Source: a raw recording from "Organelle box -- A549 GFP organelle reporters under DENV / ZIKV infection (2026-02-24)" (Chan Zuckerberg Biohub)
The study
Live A549 human lung adenocarcinoma cells, each well carrying one GFP-tagged organelle marker, were imaged in 3D every 6 h on a spinning-disk confocal. Conditions were two uninfected wells, one dengue-infected well and one Zika-infected well.

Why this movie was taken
It is one uninfected control field (well A2) of many fields collected to compare organelles with and without virus; nobody chose it for what it shows. Two grey panels show the same field. Left: GFP-tagged TOMM70, marking the mitochondrial outer membrane, as a maximum projection that may not span the cells' whole depth; gamma 0.7, fixed contrast, brightest parts can saturate. Right: label-free phase reconstructed from brightfield, one plane, so the panels do not cover the same depth. Scale 0.352 µm per pixel (each panel about 210 µm wide). Only 4 frames, at 0, 6, 12 and 18 h after the first frame; cells can move, divide or detach unseen between them. No correction for bleaching, drift or focus was added. Nuclei and cell membranes have no marker shown here.

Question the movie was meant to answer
Without virus, what do the cells and their TOMM70-labelled mitochondria look like over 18 h, and what, if anything, changes in number, position, shape or brightness?

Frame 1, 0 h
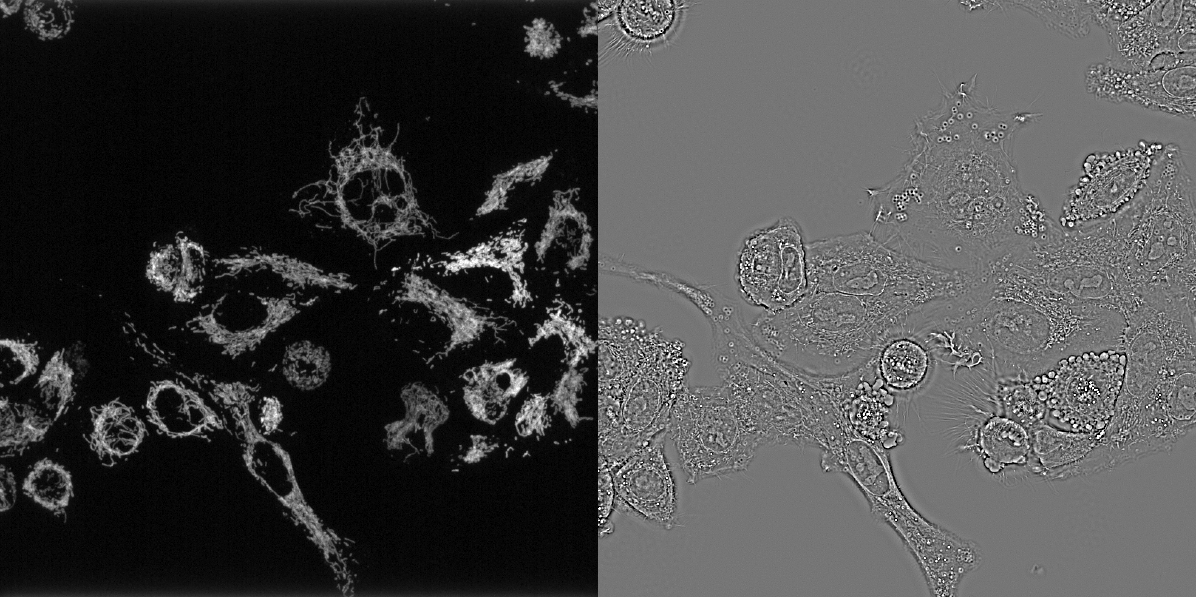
A549 cells are lung carcinoma cells that adhere, crawl and divide. Their mitochondria form a network that is moved along microtubules and remodelled by fusion and fission. TOMM70 is an outer-membrane receptor that hands chaperone-bound precursor proteins to the import machinery, so its GFP tag outlines the organelles but does not report their membrane potential or respiration. Dengue and Zika remodel host membranes and can alter mitochondrial shape; this uninfected well shows how much the cells vary without virus.

At the start, mostly spread cells form a loose patch beside open substrate, and their mitochondria crowd around unlabelled nuclei, seen as dark gaps. Network form already differs between neighbours: one broad, thin cell sends long tubules outward, whereas others pack shorter rods densely, and an elongated cell aligns its mitochondria along its axis past the nucleus. A smooth, round cell near the centre holds short, scattered mitochondria around a clear middle, which suggests mitosis, when fission normally rises, although rounding from stress is possible without a DNA marker. Some cells are studded with vesicles or blebs, perhaps stressed, so virus is not needed for this appearance. TOMM70 brightness also varies between cells, probably through differences in tag expression, mitochondrial packing and sampled depth.

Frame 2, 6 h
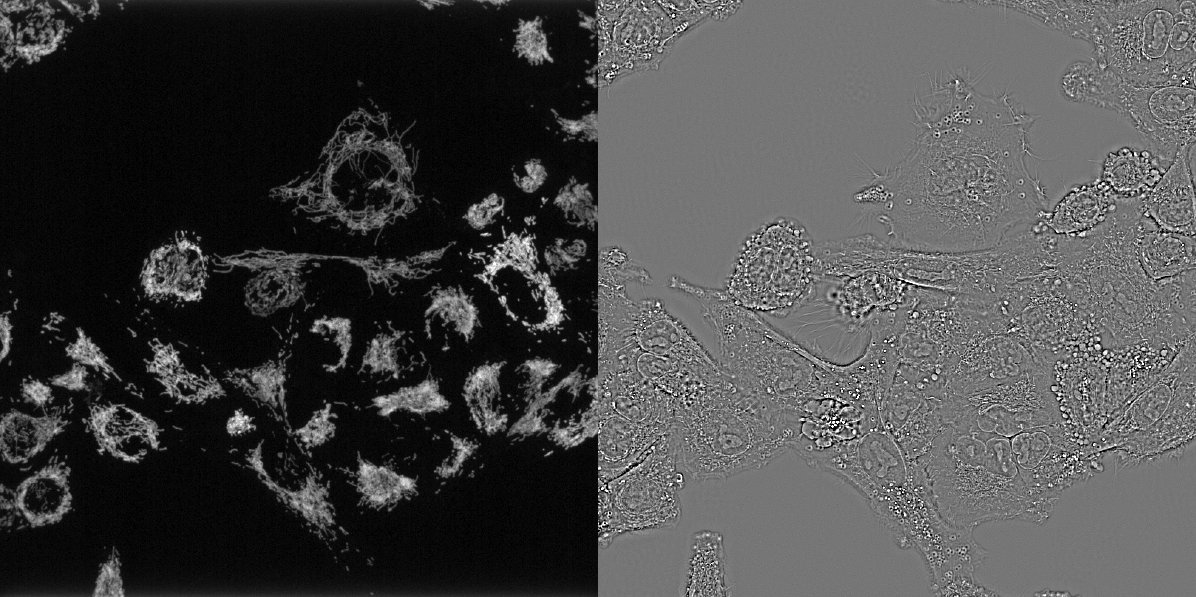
The uninfected cells have spread and rearranged into a more continuous sheet: they now cover roughly two thirds of the field, up from just under 60%, and flat cells have taken nearly a third of the lower open substrate. Several more compact mitochondrial clusters now lie there, but migration and division cannot be separated across 6 h. The round cell is no longer recognisable; spread cells near its former place fit mitotic exit and re-spreading, although its daughters cannot be traced. At the upper right, two small, vesicle-studded cells stand where one elongated cell was, possibly daughters, but a neighbour could have moved in.

The broad cell keeps long tubules that reach about as far from its nucleus as before, while a probably persistent bright cell keeps short rods in a new arrangement, suggesting that network form can last for hours within a cell. A stretched cell bundles its mitochondria into a narrow cable, probably along aligned microtubules. Below it, cells have withdrawn from substrate they covered at 0 h, and fine fibres fan across it, consistent with adhesions left behind. A compact, granular cell with a dim mitochondrial cage stands at their origin. It is probably a flat cell that pulled in, though the dim round cell could have moved there. To its left the rounded cell with a two-lobed mitochondrial cage persists, now studded with vesicles. Sheet expansion therefore includes local withdrawal.

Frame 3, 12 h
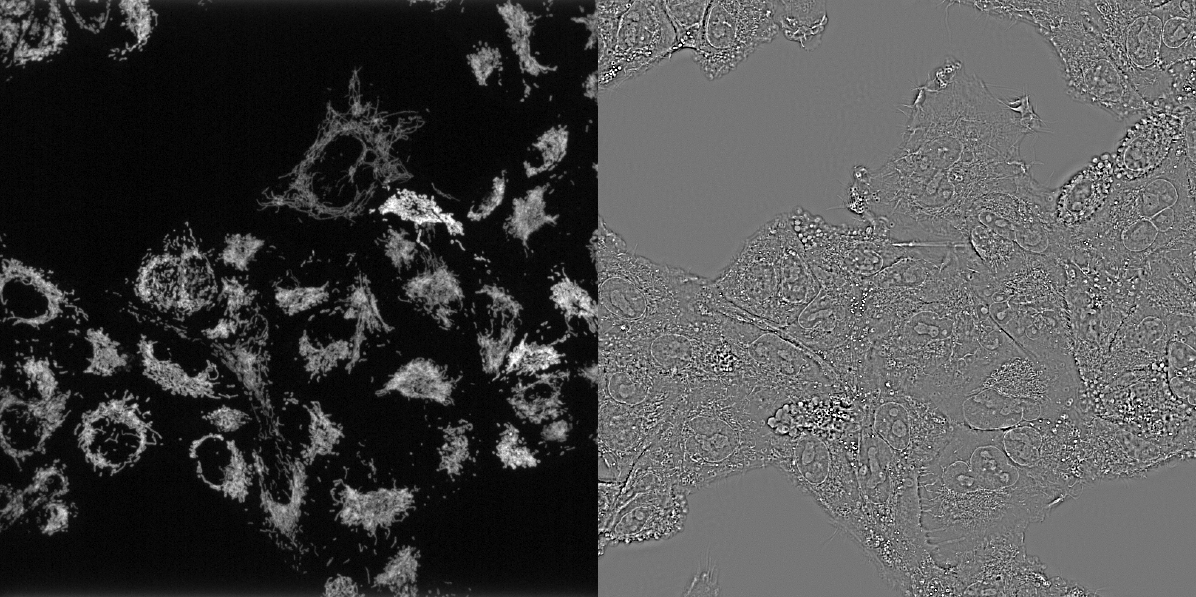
The uninfected sheet keeps closing up: cells cover about three quarters of the field, including the gap crossed by retraction fibres at 6 h, and the lower edge has advanced on one side. At the bottom, a separate cell has withdrawn from the field except for a faint fringe with fibres, so spreading and withdrawal still coexist. TOMM70-marked clusters are more numerous and closer together, which fits immigration, division or both. Division now has a good candidate: at the lower left, one cell with a single mitochondrial cage about 20 µm across at 6 h has been replaced by two cages about 11 µm across, around two smaller nuclei. The act itself fell between frames.

The round, vesicle-studded cell on the left is replaced by flat cells with clear nuclei, and the two-lobed mitochondrial cage with its vertical seam, present at 0 and 6 h, remains there. It is probably the same cell or adherent pair, so its rounded state was reversible rather than the start of death. The pair at the upper right stays granular but elongates. The mitochondrial cable is gone, probably because its cell shortened or moved, allowing the microtubule array to reorganise.

The broad cell retains long tubules, but their TOMM70 signal is about a fifth weaker than at 0 h. A very bright cell with short rods now abuts it, perhaps the earlier bright cell after migrating or one of its daughters. TOMM70 elsewhere is neither dimmer nor fragmented across the sheet, so the fading belongs to this cell: thinner spreading, less tag made or a depth shift could cause it.

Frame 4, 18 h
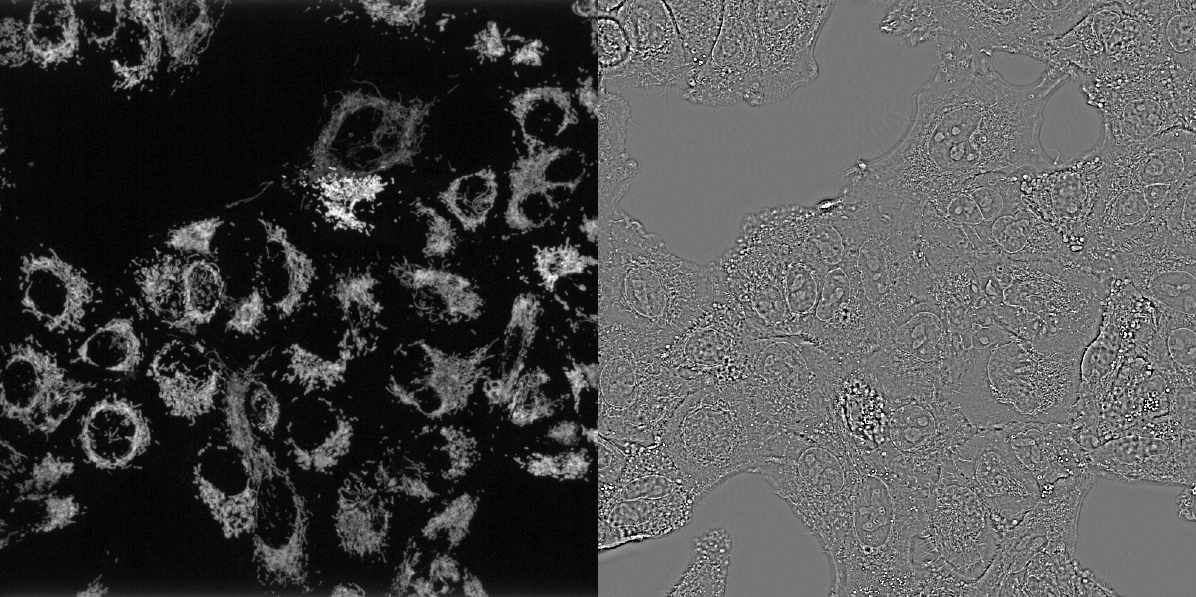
The uninfected sheet keeps joining up and covers about 85% of the field. The broad cell, which had ruffled, free upper edges at 12 h, now meets cells above it and to one side, leaving two enclosed gaps separated by a thin arm. Its smooth, inward-curving edges suggest tension between adhesions, probably carried by actin and myosin. The upper-left group has also advanced, and the cell that withdrew from the bottom, or another like it, again reaches into the open substrate there.

More TOMM70-marked networks form rings or crescents around clear nuclear gaps, where compact caps were commoner at 12 h; rings were also common at 0 h, so this is a change of balance rather than a new form. Cell flattening or mitochondrial transport could cause this, but so could a shift in sampled depth. Near the centre, a probably persistent cell has opened its cap into radiating tubules.

One of the vesicle-studded pair appears to have flattened. By contrast, a compact, granular cell within the sheet seems to be the one present near this place in every earlier frame. Mitochondria still lie at its position, but as a fainter ring instead of the bright clump of 0 and 6 h. Its state has therefore lasted for 18 h without virus, unlike that of neighbours that re-spread. The broad cell keeps its tubules, drawn nearer its nucleus and about 30% dimmer than at 0 h, and its bright neighbour keeps its short rods. There is still no sheet-wide fragmentation or loss of TOMM70 signal. The two cells at the lower left remain side by side with paired nuclei, which strengthens division as one source of the crowding without proving it.

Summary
A549 cells crawl by extending their edges, adhering and contracting, while motors move mitochondria along microtubules and fusion and fission set network length. At 0 h the uninfected cells formed a loose patch covering just under 60% of the field, including one smooth, round cell near the centre that was possibly in mitosis. By 6 h flat cells had filled nearly a third of the lower open substrate, a stretched cell had drawn its mitochondria into a cable, and retraction fibres marked local withdrawal. By 12 h cells covered that gap, the cable was gone, TOMM70-marked clusters were more numerous, and one cell at the lower left had probably become two. By 18 h the broad upper cell had joined cells above it around two enclosed gaps, and the sheet covered about 85% of the field. Mitochondrial layout changed as cells spread, stretched and packed together, while long tubules and short rods persisted in apparently the same cells. Some substrate stayed open throughout. Immigration and division could both have added to the crowding.

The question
This movie answers the question partly. Without virus, all four frames show TOMM70-labelled mitochondria around nuclei, with form ranging from long tubules to short rods and brightness differing between cells. From 0 to 18 h the area marked by TOMM70 rose from about 12% to 21% of the field, clusters came closer together, and the sheet became more continuous. Rings were present from 0 h; compact caps looked commoner at 6 and 12 h, and rings and crescents at 18 h, but counts support only a modest shift. No frame shows sheet-wide fragmentation, and the typical TOMM70 brightness of labelled mitochondria stayed within a few per cent, although the broad cell and a compact granular cell faded. Bleaching was not corrected, and signal from newly arriving or dividing cells could hide it. Six-hour gaps leave division and cell identity uncertain, and sampled depth could affect shape. One field cannot give the full range for uninfected wells.

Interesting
First, the broad cell stays large and tubular and grows about 30% dimmer over 18 h, while its very bright neighbour at 12 and 18 h holds short rods. Cell state could favour fusion: senescent cells often have elongated mitochondria (PMC11164864), and polyploidy is another guess. High tag expression could instead alter network form. The contrast is clear; its cause is a guess. Measuring tag level against tubule length across many cells, with a DNA and senescence stain and an untagged mitochondrial dye, would test this.

Second, compact, vesicle-studded states have different outcomes. A rounded cell on the left, vesicle-studded at 6 h, gives way to flat cells by 12 h over the same two-lobed mitochondrial cage seen since 0 h, so it probably re-spread. Another compact, granular cell near the centre apparently stays that way for all 18 h while the mitochondria at its position fade. Confidence is moderate. Imaging every 10 minutes with membrane and caspase reporters would separate recovery, lasting stress and replacement.

Third, mitochondria form a cable in the stretched cell at 6 h, possibly because tension aligns microtubules. The cable is clear, the mechanism uncertain. Labelling tubulin and stretching cells on narrow micropatterns, with and without mild nocodazole, would test it.

